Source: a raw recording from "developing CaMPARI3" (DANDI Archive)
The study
CaMPARI is a fluorescent calcium sensor that violet light converts permanently from green to red while calcium is high. It also dims reversibly on binding calcium, the opposite sign to GCaMP. To develop CaMPARI3, CaMPARI1 and candidate variants were expressed in mice with viral vectors and compared by two-photon imaging.

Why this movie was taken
It is one of many recordings made for that comparison. Living mouse AAV V15 D5 (P60) expresses variant 15 from a local AAV injection; visual cortex, 160 µm deep by the recording's name, 950 nm, during visual stimulation (type and timing not stored). Left: fluorescence, where active neurons darken. Right: the same area, fall below each pixel's 85th percentile in noise units, so dimming is white. Clip 0 to 59.6 s, 150 frames 0.4 s apart, each averaging 12 raw frames (1-1800 of 9640). A 124x124 px crop of the 512x512 field, enlarged 3-fold; scale not recorded. Crop and excerpt were placed using the authors' traces, not at random. Smoothing blurs brief events; motion and bleaching are uncorrected. Faint mottle is noise; movement, bleaching, stray light or vessel shadows can also show.

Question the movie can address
Does the sensor's fluorescence change during the clip, where and when, and could any change be something other than calcium?

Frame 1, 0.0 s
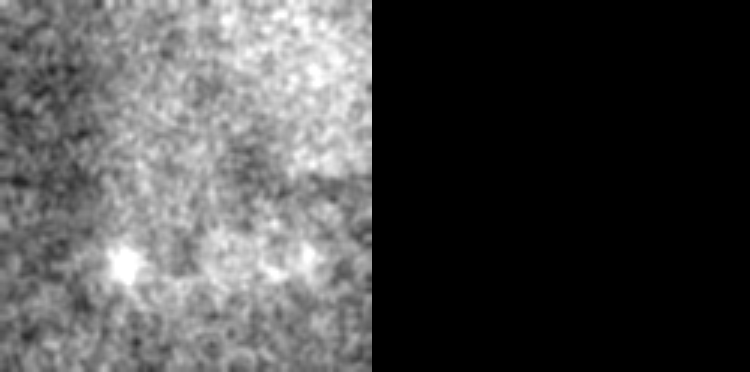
Neurons of the mouse visual cortex, probably in upper layer 2/3 at this depth, are resting at or near the brightest level of their sensor. Local AAV delivery has made some of them express CaMPARI variant 15, a circularly permuted fluorescent protein joined to calmodulin and a calmodulin-binding peptide. When a neuron fires, voltage-gated channels admit calcium, calmodulin grips the peptide, and the chromophore dims until calcium is pumped out. Activity should therefore appear as a reversible darkening; permanent conversion would also need violet light, and none is mentioned for this recording.

Visual stimulation should drive some neurons through thalamic and local synapses, testing whether this variant reports their calcium.

At present, one compact, very bright body, probably a strongly expressing soma or a cut through a thick process, stands beside a patchier group of labelled structures. The surrounding glow fits neuropil, densely packed dendrites and axons too fine to resolve, with uneven expression; its darker zones may be vessel shadows or poorly labelled tissue. The blank dimming map shows no detectable fall from the high reference level, so no calcium response is evident yet. Bleaching could also make these first frames relatively bright, so this is not proof of silence.

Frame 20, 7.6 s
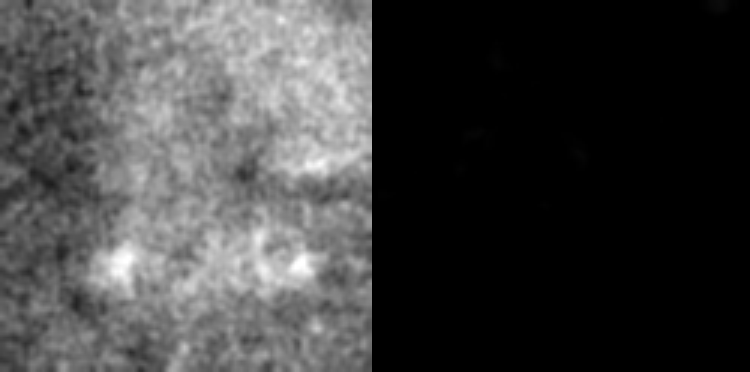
The labelled neurons and neuropil stay bright for about 7 s, then begin to dim together at the very end. Fluorescence slips about 2.5% over the first 3 s, with a slight sideways settling of the tissue, which fits early bleaching or movement; it then holds steady until 7.2 s and loses another 2% by 7.6 s. The last few specks in the dimming map are therefore probably the leading edge of a real field-wide fall rather than noise. The map could not have shown the slow early slip, because these frames are brighter than its reference level.

The brightest body looks less compact than at the start, but its brightness relative to its surroundings stays constant within about 1%, so its changing outline suggests slight brain movement, not calcium binding.

One member of the patchier group now resolves as a bright rim around a darker centre, probably a soma whose cytoplasm holds the sensor while its nucleus holds little; published CaMPARI carries a nuclear export signal [PMC7235013]. The dark band beside the bright neuropil persists, fitting a vessel or unlabelled tissue. No single cell has responded on its own.

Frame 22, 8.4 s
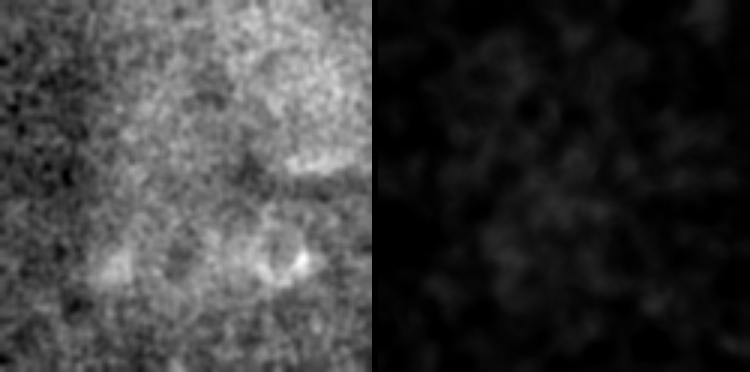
The labelled neuropil is dimming together, losing roughly 6% within 0.8 s, which could be the first calcium rise shared by many fine dendrites and axons. The dimming map goes from isolated specks to a faint, patchy veil over much of the labelled tissue, weakest in the poorly expressing zone. So quick a fall is not slow bleaching.

Visual input could produce this by driving many synapses and axons at once, though stimulus timing is unknown.

The brightest body already falls about twice as far as the rest, losing some 13% since 7.6 s, so a local response may have started here even though the map barely marks it yet. Tissue movement in depth is a rival: the neighbouring soma's rim looks more complete, and a round dark profile, perhaps an unlabelled soma or a nucleus, becomes clearer between them. Those changes in form suggest a shifted optical section. The rimmed soma dims only as much as its surroundings, so it gives no clear sign of firing. Whether the dimming lasts, and whether these shapes return, should help separate the two.

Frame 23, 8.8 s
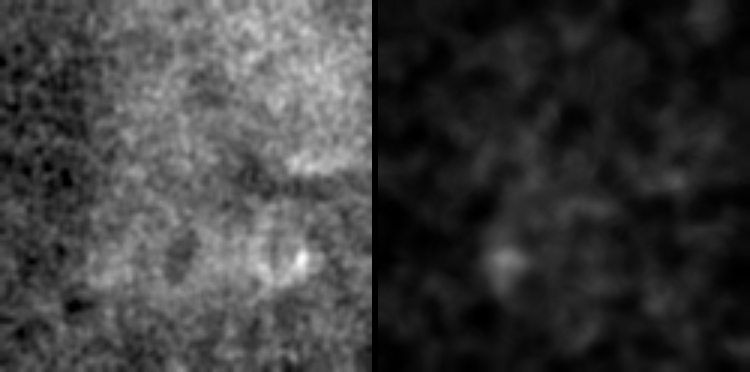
The compact labelled body that was brightest at the start is losing fluorescence faster than anything around it. In about 1.2 s it has shed a fifth of its light, against 8% for the rest of the field, and the strongest spot yet in the dimming map now sits over it. If this is a soma or thick process, a burst of spikes could have opened its voltage-gated calcium channels, so that calcium-bound sensor dims throughout its cytoplasm.

Movement is the main rival. The fall leaves a faint patch on one side of the body, and the dark profile beside it sharpens into an oval, as though the optical section had shifted again. The neighbouring soma keeps its brightest rim segment nearly in place and does not fade relative to its surroundings, which argues against a large sideways shift but not a small change in depth.

The neuropil's shared dimming persists and deepens, so it is not single-frame flicker, though a focus change could also produce it. Recovery without a return of the earlier shapes would favour calcium.

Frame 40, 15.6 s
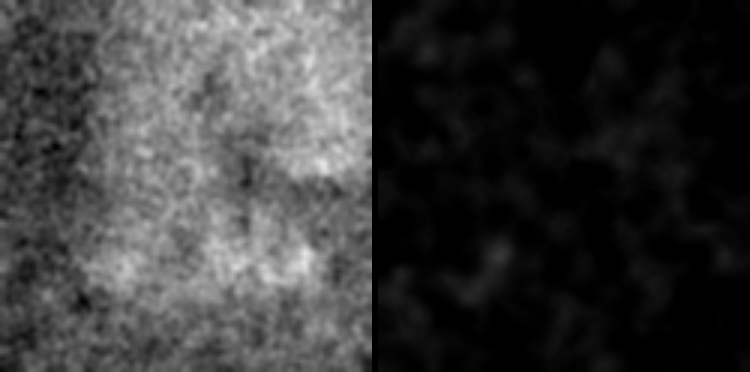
The labelled neuropil and the compact body beside the dark oval go through a slow dimming and are about halfway back by 15.6 s, as expected if calcium rose and is being pumped out. The body's fall is deepest near 11 to 11.6 s, when it has lost nearly 30% of its light against about 12% for the neuropil; it starts to ease while the neuropil is still at its lowest, near 12.4 s. By 15.6 s each has regained roughly half its fall, though the faint map makes recovery look more complete. A diffuse bright patch has returned over the body. Recovery rules out bleaching as the sole cause, and several seconds is too long for a single-frame jolt.

If this is calcium, a spike train probably loaded the body while shared input drove the surrounding dendrites and axons. Slow calcium release from the sensor could prolong both: after spike trains in cultured axons, CaMPARI dimming took 3 to 15 s to recover [PMC7235013].

The tissue slides slightly sideways during the fall and back again, but by far too little to hide a body this size. The oval stands out during dimming and softens on recovery, so a slow excursion in depth remains a rival.

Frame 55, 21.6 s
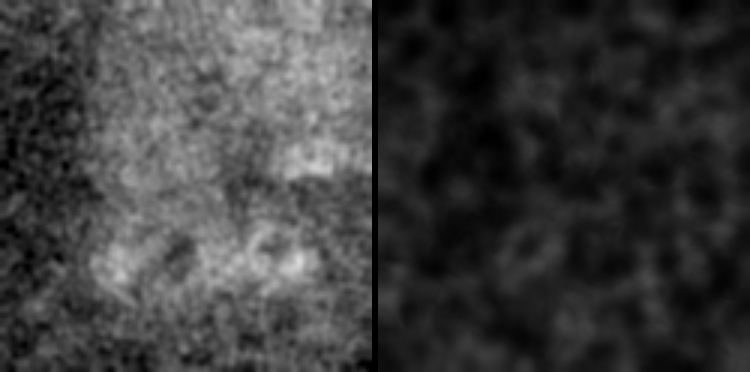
The labelled neuropil recovers to within about 6% of its first bright level by 18 s, then begins a second shared dimming about 12 s after the first. The part not regained fits bleaching or a slight lasting shift of the tissue; the near-black map hides it, because its reference lies below the opening frames. The compact body also stays less bright against its surroundings than it was at the start. A faint veil returns from 20.4 s and deepens by 21.6 s.

A repeated visual stimulus could again admit calcium into many dendrites and axons, but without its timing two similar onsets do not prove a response. Poorly and well labelled tissue lose about the same fraction of their light, which fits out-of-focus neuropil signal, blood absorption or a focus change. The dark oval and the rimmed soma's centre sharpen again, so movement in depth remains a strong rival.

A faint ring of dimming overlaps the oval, perhaps calcium-bound sensor in cytoplasm around a nucleus, but it barely exceeds the mottle. The bright patch beside the oval persists, so the earlier strong local dimming has not clearly recurred.

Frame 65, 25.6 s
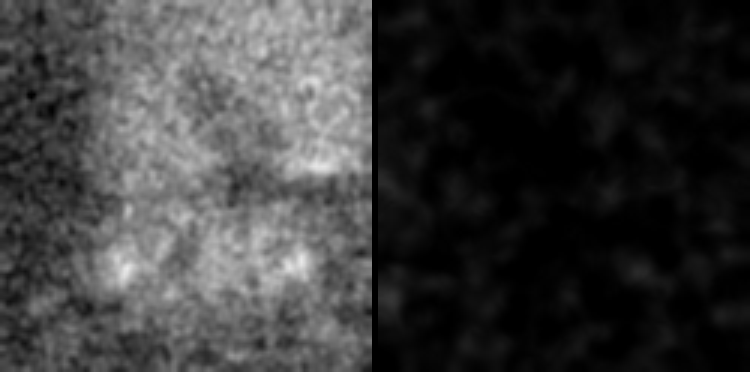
The labelled neuropil completes its second shared dimming, reaching its deepest around 22.4 to 22.8 s, easing through 23.6 s and returning almost to its earlier level by 25.6 s. At about 7% it is little more than half as deep as the first. If calcium is the cause, this was a smaller, more evenly spread load, with many dendrites and axons clearing calcium together.

The compact body dims a few per cent more than its surroundings, at the edge of what other spots in the tissue show, so it may load weakly; nothing like its strong fall near 11 s recurs. The faint ring around the dark oval lasts until about 22.8 s and may be sensor-filled cytoplasm around a nucleus, loading weakly too.

The rimmed soma's outer flank also dims patchily, beside a spot with no fall. That one-sided pattern suggests a small tissue shift more than whole-cell firing. By 25.6 s the oval and the soma's hollow centre have softened again as fluorescence recovers. This repeated link between sharpness and dimming keeps slow depth movement a strong rival, and without stimulus times the recurrence cannot decide.

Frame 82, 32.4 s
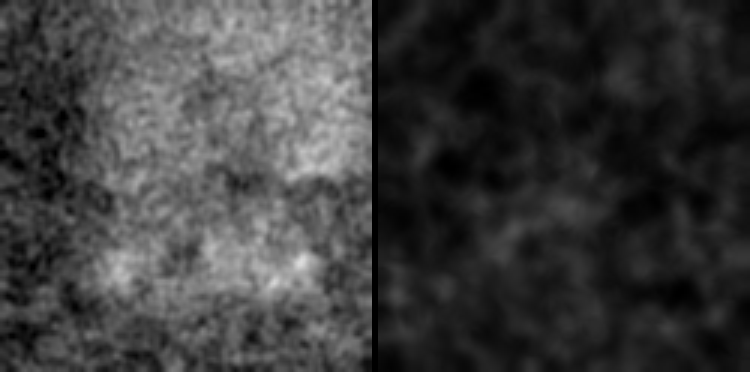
The labelled neuropil recovers from its second dimming to a peak near 28.4 s, then begins a third in two steps. It slips about 3% by 30.8 s, pauses, then falls steeply from 32.0 s, about 12 s after the second steep fall. The dimming map is almost black at 28.0 to 28.8 s, gains faint patches from about 30 s and carries a broad veil by 32.4 s. Repeated visual drive, loading many dendrites and axons with calcium together, would fit this rhythm.

The link between sharp outlines and dimming weakens here: the rimmed soma's hollow centre and the compact body are clearest around 30.0 s, before much dimming, and soften as it deepens. Slow depth movement may still occur, but it no longer tracks the shared fall so neatly.

The poorly labelled zone darkens too, but loses less light than the bright neuropil, roughly in proportion to its brightness. Stray light from a stimulus screen should add the same amount everywhere, so this counts against it; changing blood absorption or focus would scale with brightness and stays possible. The compact body fades slightly more than its surroundings without a strong spot in the map.

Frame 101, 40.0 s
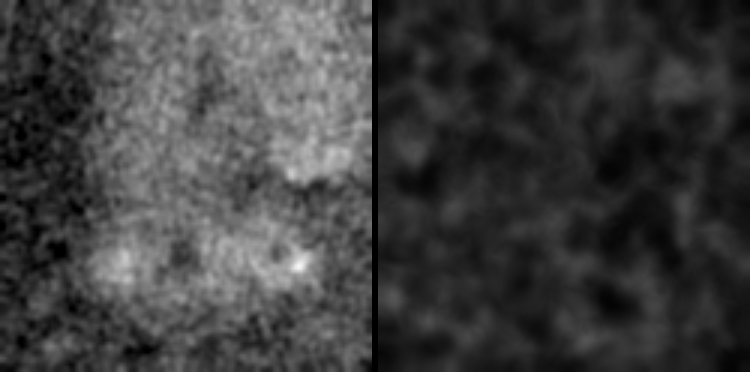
The labelled neuropil completes its third shared dimming and soon dims again, without a strong response confined to one cell. Fluorescence is lowest near 33.2 s, stays low for some 4 s until about 36.4 s, is much of the way back by 38.8 s, and then drops about 4% to be as dim at 40.0 s as in most of the third trough. Calcium entering many dendrites and axons under repeated visual drive could sustain the third fall, but the new one comes only about 8 s after the last steep onset and does not fit the 12 s rhythm.

In this new fall dim and bright tissue lose almost the same amount of light, unlike the earlier shared dimmings, so stray light or another whole-field change explains it at least as well as calcium.

The compact body lost about 5% more than its surroundings during the third dimming, perhaps a weak local load, but adds nothing to the fall at 40.0 s.

The rimmed soma shows a hollow centre at 33.6 s during dimming and at 38.8 s after recovery, further loosening the link to focus. A faint fall lingers on its inner lower rim while its outer flank brightens by 38.8 s. Such opposite changes suggest a small tissue shift.

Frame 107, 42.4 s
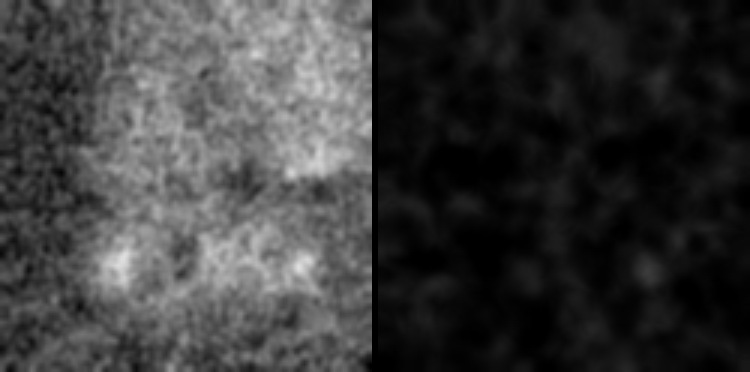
The labelled neuropil quickly reverses the dimming that had just begun, returning close to its earlier bright level by 42.4 s. The veil thins from about 40.4 s, so this was a brief event rather than a sustained one: it reached nearly the depth of the third dimming but lasted only 2 to 3 s, against several seconds for that one. If calcium caused it, a short-lived load in dendrites and axons was pumped out fast. The poorly labelled zone darkened and brightened by almost as much light as the bright neuropil, so a whole-field change in light explains it at least as well.

The compact body stays bright against its surroundings, giving no sign that its strong fall near 11 s is recurring. A faint patch just above the dark oval outlasts the general veil until about 41.6 s, perhaps local calcium in a process, but it barely exceeds the mottle.

The rimmed soma loses its hollow centre abruptly by 40.4 s and its bright rim softens, suggesting slight tissue movement. That also makes the weak fall lingering on its inner lower rim poor evidence of firing.

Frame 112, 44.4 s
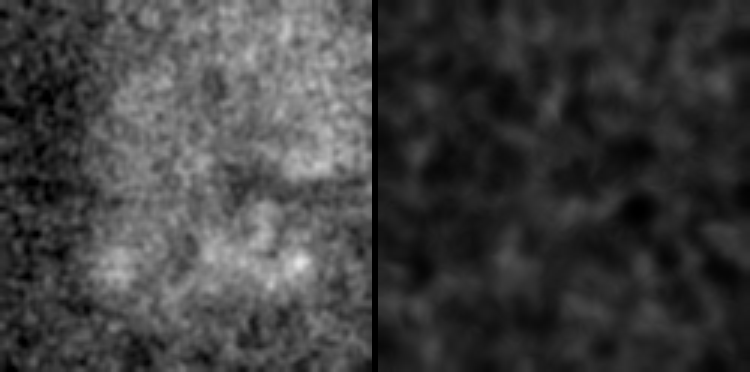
The labelled neuropil starts a fourth full shared dimming: fluorescence holds high to about 43.2 s, slips faintly by 43.6 to 44.0 s, then drops across the field by 44.4 s. This steep fall comes 12 s after the third, so, setting aside the brief dip near 40 s, the rhythm is regular. Such timing would fit a repeated visual stimulus loading dendrites and axons with calcium.

The poorly labelled zone looks as though it darkens most, but it loses slightly less light than the bright neuropil, and about the same fraction, near 4%. Extra light from a screen should change all tissue by equal amounts, so the evidence for it is weak this early. A loss in proportion to brightness fits calcium spread evenly through the neuropil, but also blood absorption or a change in focus.

The compact body fades a little faster than its surroundings, and the map shows a weak patch between it and the oval, not yet the strong spot of 11 s. The rimmed soma's upper edge brightens and sharpens against the shared fall, probably a slight tissue shift.

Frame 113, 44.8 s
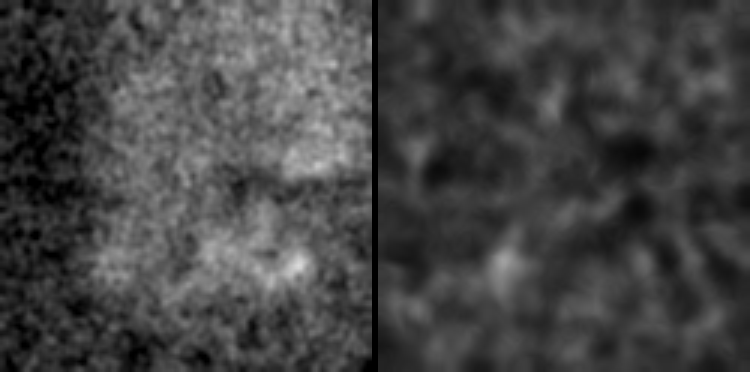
The compact body beside the dark oval again loses fluorescence faster than its surroundings, so its strong local response near 11 s now appears to be recurring. The weak patch of 44.4 s, on the body's oval-facing side, grows within 0.4 s into the strongest spot in the dimming map, while the body fades towards the neuropil. The shared veil also deepens. The body's extra fall had begun by 44.4 s, so local and shared dimming start almost together, and smoothing blurs any shorter lag.

A burst of spikes opening calcium channels in this cell or process would fit. A neuron tuned to only some stimuli could respond no more than weakly during the second and third shared dimmings, but that is a guess without stimulus records. A uniform change in screen light should not single out this body.

Movement remains possible: the rimmed soma's upper edge has faded again. However, the oval softens here, whereas it sharpened during the first fall, so the same depth shift is less likely to explain both.

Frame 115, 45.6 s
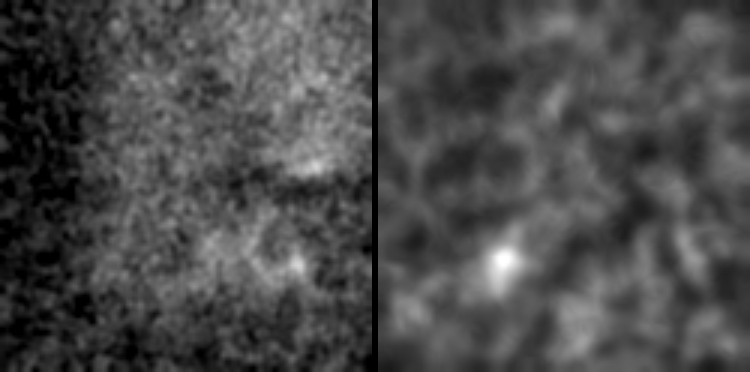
The compact body's response builds rather than flickers. Its fall deepens at each step over 0.8 s, holding the same position and tapered outline, until it far exceeds anything else in the dimming map and the body merges into the neuropil. This confirms the recurrence of its strong local fall near 11 s. If a spike train is the cause, calcium is probably still entering faster than pumps remove it, or the sensor is still binding it, so more of the cytoplasmic sensor enters its dim state.

The neuropil's shared dimming also deepens. The poorly labelled zone darkens with it, losing less light but a similar fraction, which added background light would not explain; even calcium load, absorption or focus remain open.

The rimmed soma's bright lower rim and the labelled edge along the dark band move slightly sideways together, but a shift that small would cost the body only a per cent or two, against about 15% seen. A change in depth is harder to exclude: the soma's hollow centre opens and the labelled edge sharpens by 45.6 s. The streaky fall along the soma's outer flank also fits slight movement.

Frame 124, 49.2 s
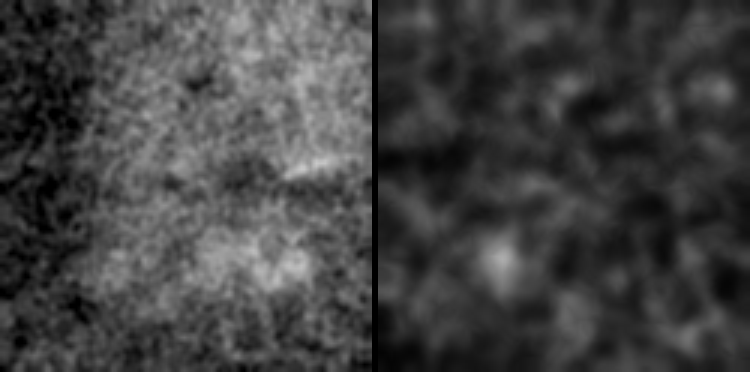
The compact body reaches its strongest dimming and then starts to recover, as expected if calcium entry stopped and pumps began clearing it. Its local fall peaks around 46.0 to 47.2 s, about 2 s after onset, and eases from 47.6 s, but only about a third of it has been regained by 49.2 s, when the body is still little brighter than the neuropil. This quick fall and slower reversal resemble the first response, peaking near 11 s, and suit a spike train with calcium leaving the sensor gradually.

The neuropil's shared dimming lasts about 4 s, until about 48.4 s, then lifts. The body lags behind that lifting, fitting a larger local calcium load and adding to the case against a common light change.

Movement is not excluded: between 47.2 and 48.0 s the labelled edge along the dark band becomes a thin slanted line, just as recovery starts. The rimmed soma keeps its rim and shows no comparable response, although it shifts by the same small amount.

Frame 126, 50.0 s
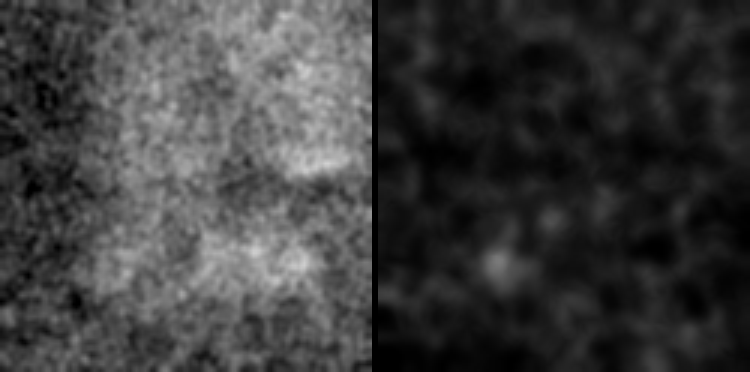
The compact body is still clearing its load, if calcium is the cause, while the neuropil around it is about three quarters of the way back to its brightness before this event. The shared veil fades step by step by 50.0 s, but the body has regained less than half of its own extra fall, and its spot is the clearest left in the map. That lag, some 5.5 s after onset, strengthens the case for a larger load in this cell or process, with pumps and slow release from the sensor setting the tail. The poorly labelled zone recovers along with the bright neuropil, so the shared part could still be a change in absorption or focus.

The tissue also shifts during this recovery: by 50.0 s the thin slanted line along the dark band thickens, the rimmed soma loses its hollow centre, and the dark oval reappears. The residual fall also changes outline slightly, so movement may shape this tail. A faint spot above the oval appears only at 50.0 s and could be noise.

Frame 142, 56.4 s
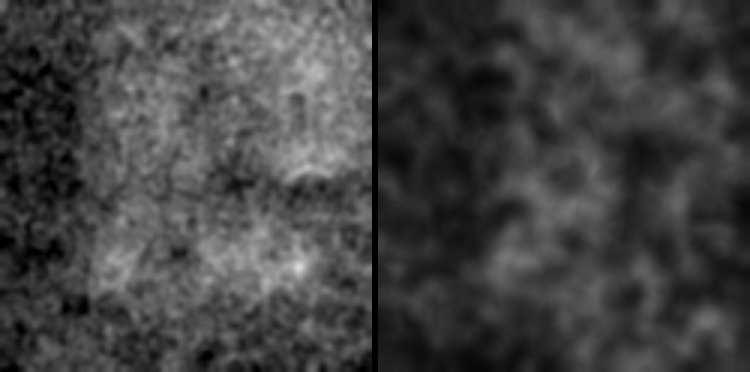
The labelled neuropil returns to its high-fluorescence state by 54.4 s, then begins a fifth full shared dimming. The compact body regains most of its brightness against its surroundings by 50.8 s, in a last quick step, and its distinct spot disappears from the map. Before the neuropil fully recovers, a small general fall of about 1% passes at 51 to 52 s, much weaker than the dip near 40 s. The broad veil then appears between 55.2 and 56.4 s, and its steep part comes 12 s after the last one, so the rhythm holds. Repeated visual drive loading dendrites and axons with calcium remains plausible.

The poorly labelled zone loses less light than the bright neuropil but about the same fraction, which argues against purely additive screen light, though not against changes in blood absorption or focus.

The compact body fades, and a modest patch covers its oval-facing side, barely above the veil. Its strong local fall has not recurred by 56.4 s. The labelled edge along the dark band also sharpens into a thin arc, as the tissue shifts slightly sideways again.

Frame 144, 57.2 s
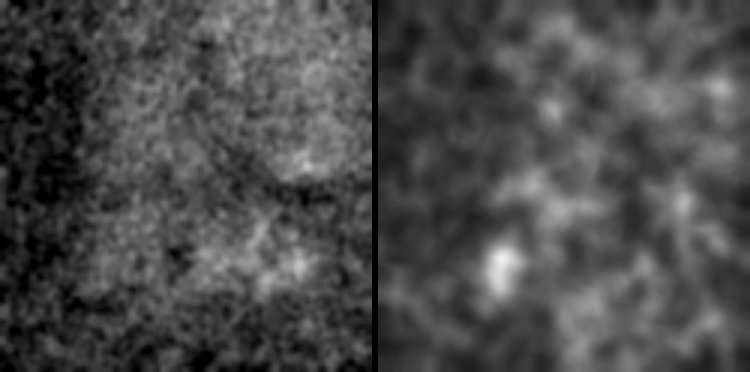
The compact body beside the dark oval responds locally for a third time, again close on the start of the shared dimming, here about half a second behind it. The modest patch on its oval-facing side strengthens at each step over 0.8 s into the strongest fall in the map, while the body fades into the neuropil. A spike burst loading its cytoplasm with calcium fits this repeated place and timing.

Strong responses accompany the first, fourth and fifth shared dimmings; the second and third brought at most a weak extra fall, a third of this size or less. Selectivity for certain stimuli could explain that, as could variable firing from trial to trial; the consecutive responses make a strict every-third-cycle pattern unlikely.

The neuropil's veil deepens too and reaches the poorly labelled zone, though more weakly. Tissue movement also accompanies the onset: the thin arc along the dark band breaks into a blunt patch, and the rimmed soma's single bright spot spreads into separate rim segments. The sideways part of this shift is too small to account for the body's fall, but a change in depth remains a rival, and recovery is not yet visible.

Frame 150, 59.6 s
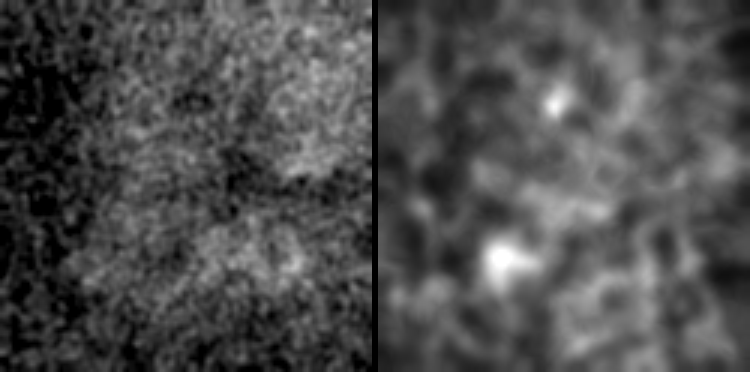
The compact body stays strongly dimmed to the end of the clip, about 3 s after its third response began. Its local fall is nearly level by 57.6 s, deepens slightly by 58.8 s and spreads towards the dark oval by 59.2 to 59.6 s. Sustained spiking could keep calcium in its cytoplasm, with spread into a neighbouring part of the cell. The spread coincides with a small sideways shift of the tissue, however, which could carry the dark oval over formerly bright tissue.

A second compact site, in the neuropil well away from the body, was only a weak spot at 57.2 s; its fall grows from 58.8 s as a small patch there darkens by about 8% against its surroundings. It may be another process or soma loading later, but this is its first clear fall.

Grain increases in the final frame, as smoothing probably runs short of frames, but it does not explain a fall that builds over three frames. The rimmed soma's hollow centre also reopens without a matching fall, suggesting movement. The shared veil turns patchier but does not lift.

Calcium best fits the body's repeated responses, the first two of which recovered, though not quite to the opening brightness. The shared dimming remains ambiguous without stimulus times.

